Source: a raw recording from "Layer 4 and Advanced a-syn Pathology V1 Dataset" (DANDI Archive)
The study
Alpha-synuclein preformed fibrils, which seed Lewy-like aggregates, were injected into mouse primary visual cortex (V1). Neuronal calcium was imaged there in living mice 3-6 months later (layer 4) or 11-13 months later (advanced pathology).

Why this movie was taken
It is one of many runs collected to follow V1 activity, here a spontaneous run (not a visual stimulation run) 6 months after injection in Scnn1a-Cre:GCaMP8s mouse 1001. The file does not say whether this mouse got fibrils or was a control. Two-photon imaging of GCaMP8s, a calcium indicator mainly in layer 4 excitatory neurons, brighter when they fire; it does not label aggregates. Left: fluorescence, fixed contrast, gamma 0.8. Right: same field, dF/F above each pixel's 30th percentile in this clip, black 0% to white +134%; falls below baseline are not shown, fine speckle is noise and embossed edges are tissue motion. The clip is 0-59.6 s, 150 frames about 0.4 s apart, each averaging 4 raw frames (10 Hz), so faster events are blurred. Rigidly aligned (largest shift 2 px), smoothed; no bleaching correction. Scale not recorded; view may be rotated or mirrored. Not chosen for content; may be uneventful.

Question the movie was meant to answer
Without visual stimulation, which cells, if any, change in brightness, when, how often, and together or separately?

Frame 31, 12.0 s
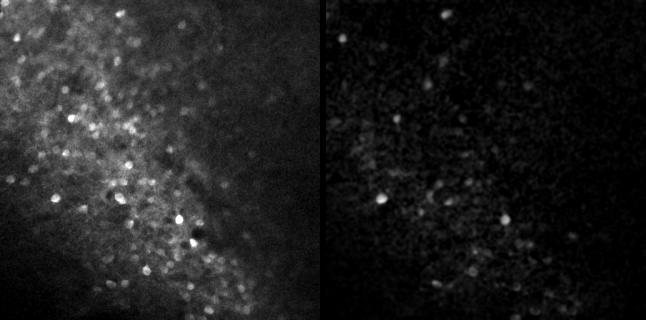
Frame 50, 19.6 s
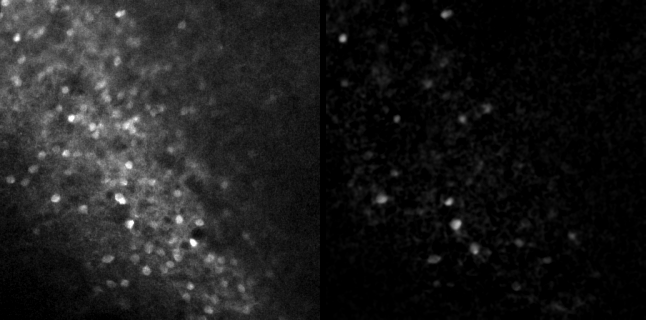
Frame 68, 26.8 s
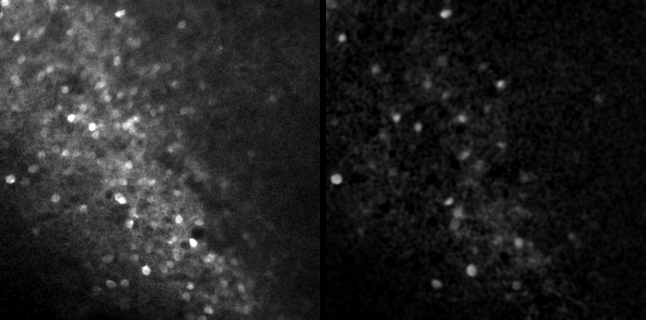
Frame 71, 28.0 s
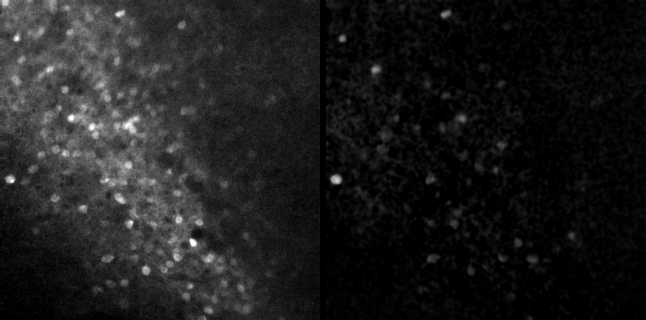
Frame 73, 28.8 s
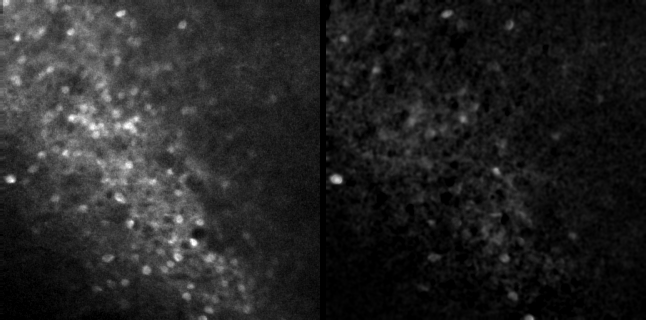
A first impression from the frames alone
Two overlapping mid-band elements exchange activity at one site. Through 26.8 s the active element here is small and wedge-shaped. At 13.6-15.2 s it lies against a soma-sized dark hole in the dF/F map. From 30.0 s a ring and then a full rounded soma brightens about half a soma-width away, roughly where the hole was, and a dimmer lobe remains on the early element's side at 34.0-35.6 s. The notes treat these as two mid-band neurons without saying that they overlap. One reading is two partly overlapping neurons that swap activity around the 27-30 s movement. Another is a small axial shift that trades the cap of one cell for the middle of another. This site is therefore a sensitive test of whether the stepwise change in the active set is firing or focus.

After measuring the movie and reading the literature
Two touching neurons, active one after another
What looks like one bright spot is very probably two touching brain cells: one is active for most of the first 27 seconds, the other takes over about two seconds later, both are active together for several seconds, and a change of focus probably explains little of it, though this could not be tested directly.

First, what could not be tested. There is no z-stack, second colour or behaviour record, and no frame between 30 and 37 s in which both elements are quiet. One later test went partly against me: 12 of 110 low-activity sites change contrast across the swap, against 2 of 110 between earlier windows. Some change of plane may therefore have happened.

What is seen is one site with two touching bodies, about 6 px apart, whose activity footprints share 7% of their area. The first reader described it correctly, though the wedge shape is partly a dF/F effect. The smaller body (A) is active from about 5 s and fades over 27-28.4 s. Both are near baseline for one to two seconds. The larger body (B) then climbs from 29.6 s to a plateau at 31-37 s. It is not a clean exchange: A stays at about a third of its peak in 15 of 16 frames while B is high at 30-37 s, and in 0 of 9 frames at the same B level later. Dropping nearly clipped pixels does not alter this.

Two separate structures is the firm part (about 92%). Two fixed templates explain 91% of the change, and one alone at most 63%. In the same plane during a grating run, the two points do not correlate (-0.00) although the point between them follows both. That is 1 of 1 testable movie; the swap itself is absent there.

Firing rather than focus as the main cause is likelier, but I put it at only 80%. The quiet outlines before, at and after the turnover agree (0.981-0.991) while the active images do not (0.84), and both cells fluctuate above nearly fixed floors. Yet B's quiet level wanders by about 20% of its rise in either direction, and image correlation is a weak gauge of depth with a cytoplasmic label.

The pair is not special. Of 132 active sites, 41 step down and 56 step up across the swap; opposite steps occur in 10 of 37 close pairs, against 9.8 by shuffle. Spontaneous fidgets in mouse visual cortex are known to raise some neurons and depress others, which would fit, but the cause here is untested.

The nearest known result I opened is the unmixing of neighbouring cells; nothing beyond this one instance is new. Frame averaging could not produce it, though a 60-s excerpt hides how often it recurs. The practical point is that one region of interest here would merge two cells and hide the turnover. The mouse's treatment is unknown, so nothing follows about synuclein.

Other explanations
1. Axial shift trading the cap of one cell for the middle of another, as the main cause: about 14%; as a minor contributor, quite possible. For: residual jitter grows from about 27 s (up to 0.5 px); 12 of 110 low-activity sites change contrast. Against: quiet outlines return, both elements coactivate in 15 of 16 frames at 30-37 s, both fluctuate over seconds above nearly fixed floors, and no uniform field change is seen. Not tested directly.

2. One cell with two parts, such as soma plus thick process: about 6%. Against: IoU 0.07 and seed correlation -0.00 in the other run. A is smaller than B, so A as the cap or process of a second, out-of-plane cell remains open; that is still two cells.

3. Lateral motion as the whole: <2%. Shifts are <=0.5 px against a 6-px separation. A's late trace does correlate with x shift (raw -0.60; unmixed -0.44 over the late period, -0.30 at 30-40 s), so some of its small late fluctuation may be motion.

4. A special reciprocal exchange between touching cells: about 2%. For: r = -0.48 for the pair over the clip. Against: opposite steps occur in 10 of 37 close pairs, shuffle mean 9.8 (5-15); r<-0.4 in 6 of 45 close pairs (13.3%) against 15.2% of distant ones; coactivity at 30-37 s.

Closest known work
NEAREST, opened: PMC8815790, TUnCaT. Same: neighbouring cells contaminate each other's traces and are unmixed by NMF; the Figure 1 caption describes a false transient from an active neighbour whose spatial profile does not match the cell. Differs: a method on other data. Left as new: only this one instance.

PMC7318612 (opened): z-motion in mouse V1. Says somata of about 10 um change intensity relatively little with shifts of a few microns, and that image correlation is weakly sensitive to z with a cytoplasmic label (0.81-0.96 for ±5 um), which weakens my correlation-based focus test. It used a second channel, absent here.

PMC9512619 (opened): spontaneous fidgets in visual cortex, Scnn1a mice included; 12% active, 13.9% phasic, 21.3% depressed neurons. Same: some cells rise and others fall at a spontaneous event. Differs: behaviour recorded; the passages read have no adjacent-pair analysis.

PMC8643497 (opened): fibril-seeded mice, layer 2/3 S1, higher spontaneous activity and synchrony; no overlapping-pair result in the passages read.

Not opened: PMC5871355, CNMF-E; PMC4974656, weak spatial clustering of tuning in mouse V1.

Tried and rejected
- Square-window NMF: one component included an unrelated cell at (133,212); replaced by active-minus-quiet footprints.
- Late lobe as B's spill or as clipping: rejected by matched-amplitude and unclipped-pixel controls.
- Neighbour exchange above chance: null. Close pairs with r<-0.4: 3 of 54 in rec_16238738, 1 of 43 in rec_16238736, 0 of 54 and 0 of 31 in the other mice. Treatment unknown; no group reading.
- DG footprints by regression on main-movie templates are partly circular; I rely on the template-free seeds instead.
- Low-activity-site focus test: selecting quiet sites caps possible rises, so its magnitudes are not compared with B's. Its result went partly against me.
- Injected trade of 0.2: recovered, but it is a blend of templates added to the image, so recovery is nearly guaranteed by linear fitting and is not an axial control; single-frame scatter is up to about 0.2.
- Per-cell floors: change across the swap is wider than in the early half, comparable to the late half; not decisive.
- Dark disc: 102 to 95.5 to 105.5; not decisive.
- Processing: averaging four frames cannot make two footprints or a turnover lasting seconds, but hides exact onsets. The per-pixel 30th-percentile baseline and hidden decreases shape the wedge and hole. A single plane cannot show axial overlap. The clip is 60 of 300 s, so how often the swap recurs is unknown. Unsmoothed 10 Hz data were not available.

